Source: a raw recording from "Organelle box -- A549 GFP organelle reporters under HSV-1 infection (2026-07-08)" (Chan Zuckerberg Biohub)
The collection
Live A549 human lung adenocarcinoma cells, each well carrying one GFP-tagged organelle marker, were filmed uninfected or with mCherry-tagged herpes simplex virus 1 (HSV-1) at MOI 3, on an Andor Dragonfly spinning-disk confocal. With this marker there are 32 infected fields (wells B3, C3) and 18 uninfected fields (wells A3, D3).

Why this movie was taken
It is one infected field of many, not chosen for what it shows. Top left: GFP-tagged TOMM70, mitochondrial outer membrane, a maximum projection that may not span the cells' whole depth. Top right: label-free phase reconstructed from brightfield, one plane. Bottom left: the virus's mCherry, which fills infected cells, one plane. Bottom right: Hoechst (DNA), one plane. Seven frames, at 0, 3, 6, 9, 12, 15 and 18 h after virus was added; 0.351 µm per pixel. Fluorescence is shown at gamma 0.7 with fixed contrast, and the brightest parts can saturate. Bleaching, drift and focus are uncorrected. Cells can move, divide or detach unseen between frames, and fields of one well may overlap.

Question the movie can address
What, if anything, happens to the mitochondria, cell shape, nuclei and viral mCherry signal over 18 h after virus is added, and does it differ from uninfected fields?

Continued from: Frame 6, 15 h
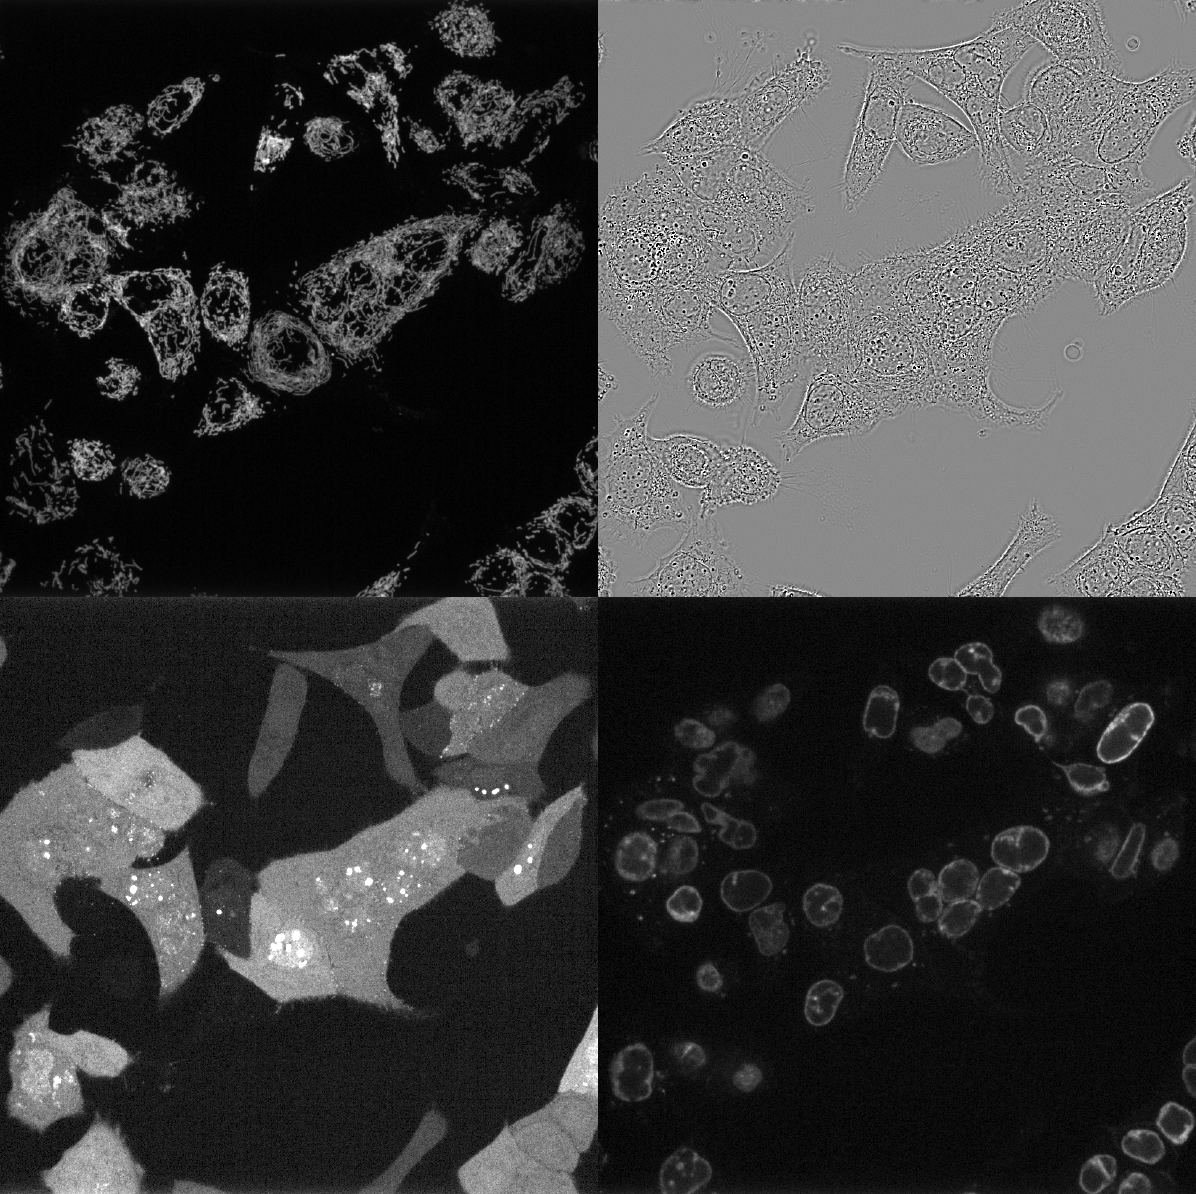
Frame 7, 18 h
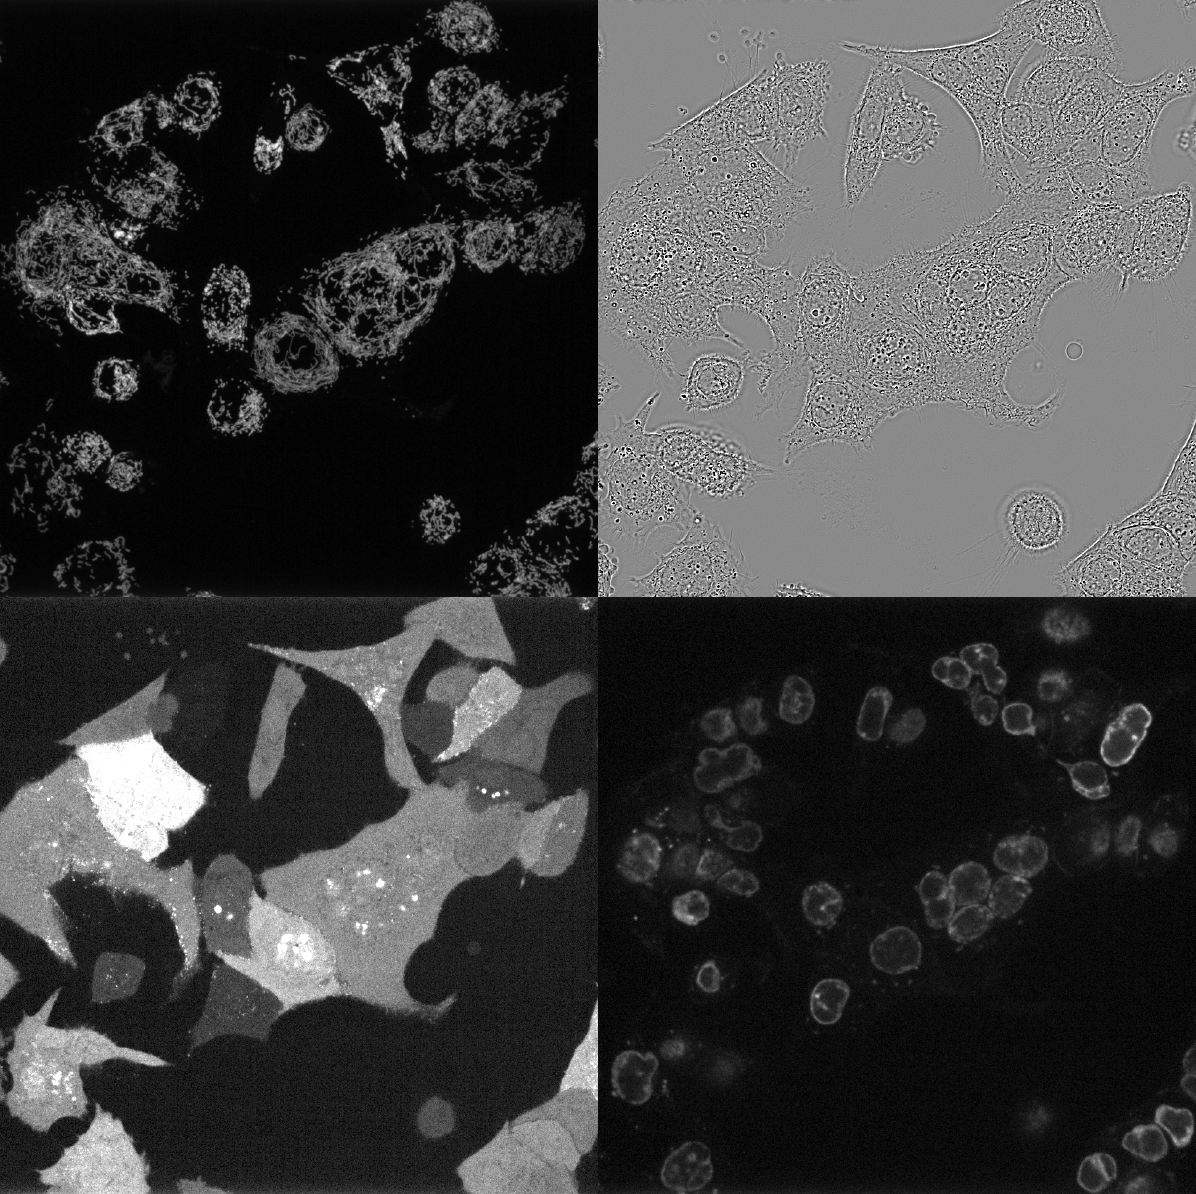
By 18 h nearly every cell expresses viral genes, and the second probable syncytium is better supported. In the left island, nuclei that lay apart in the lower cell now cluster toward their neighbours', and TOMM70 forms one web across the old boundary. Shared cytoplasm would let microtubules and motors gather nuclei this way. Its large mCherry spots have mostly given way to smaller ones, many near the margin, probably through dispersal of protein assemblies or loss of focus.

The large cell beside the first syncytium is again clearly brighter than it, with a sharp border, so their similar levels at 12 h did not mean fusion. The first syncytium keeps longer mitochondria around clustered, rimmed nuclei.

The rounded cell left of the main island and the triangular cell below it have risen from a trace to clear mCherry. The lower spindle-shaped cell has rounded up, probably losing adhesion. An mCherry-negative cell by the central gap has a blebbed edge, suggesting stress. Outside the first syncytium and its large neighbour, mitochondria are now short in many cells, including the brightest, so fragmentation is late but widespread. Four uninfected fields show no mCherry, few rim-like nuclei and islands that close their gaps, while their mitochondria shorten only slightly. Rimming and retraction therefore fit infection well; the mitochondrial difference is smaller.

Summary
HSV-1 takes over the nucleus first in these A549 cells, then alters how some cells join and attach, while mitochondria lengthen early and shorten late. At 0–3 h the cells show no mCherry and remodel; one cell condenses its DNA at 3 h and by 6 h is a pair of nuclei joined by a DNA bridge, so it very probably divided. By 6 h many mitochondria are longer and better separated, a few cells express faint mCherry, and the lower right cluster has chromatin pressed to the nuclear rim, probably by viral replication compartments. From 9 h expression is widespread but unequal, and the main island splits around a gap that stays open. A main-island group with about six nuclei shares continuous mCherry and an apparently common mitochondrial web, probably a syncytium made by viral fusion proteins. Rimmed nuclei become the majority by 15 h, and mCherry spots enlarge over several of them. At 15–18 h a second probable syncytium forms in the left island as nuclei gather and mitochondrial networks join. By 18 h nearly every cell expresses mCherry, one isolated cell has rounded, and mitochondria are shorter in many cells outside the first syncytium.

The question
The movie and four uninfected fields from two wells answer the question well for virus signal, nuclei and cell spreading, and partly for mitochondria. mCherry rises unevenly from 6 to 18 h here and stays absent in uninfected fields. Strongly rimmed nuclei go from 5 of 37 measurable nuclei at 6 h to 24 of 31 at 15 h and 22 of 31 at 18 h, against 6 of 192 in the uninfected fields at 18 h; a few scores are false positives. Cell-free area grows from about 30% to 38%, and from 36% to 45% in a field of the other infected well, while uninfected islands spread and their free area falls from 23–37% to 3–16%. Rounding alone is harder to assign, because some cells that rounded at 9 h had no detectable mCherry and one probably divided. Mitochondria are at most modestly longer than in uninfected fields at 6–12 h, depending on how objects are outlined; another study saw elongation and branching after HSV-1 (PMC9262197). At 15–18 h they break into more pieces, slightly beyond the mild shortening in uninfected fields; fragmentation is reported in a different human cell model (PMC8609356). TOMM70 also dims in uninfected fields, so most of its fall is not specific to infection. Fields of one well are not independent, and cell density differs between infected and uninfected fields.

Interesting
1. Chromatin rims can be well formed while mCherry is only a trace. The triangular cell below the first syncytium has rimmed chromatin at 15 h with mCherry about 2% of the syncytium's level, and is clearly positive only by 18 h. An intensity threshold would therefore underestimate infection stage. I am fairly sure; staining ICP4 and ICP8 at matched times would test it.

2. Mitochondrial shortening does not simply follow mCherry level. At 18 h the dim cell left of the first syncytium and the field's brightest cell both have short mitochondria, while the syncytium and its bright neighbour keep longer ones. Time since infection, host state, or networks pooled by fusion might explain this. I am fairly sure of the contrast but not its cause; single-cell tracking with a membrane-potential dye and DRP1 inhibition would help.

3. Large mCherry spots over nuclei grow in some cells, and those in the left island's lower cell mostly disappear between 15 and 18 h. They may be viral protein assemblies that disperse or leave the nucleus. My confidence is low from one plane; frequent z-stacks with capsid and ICP8 labels could decide.

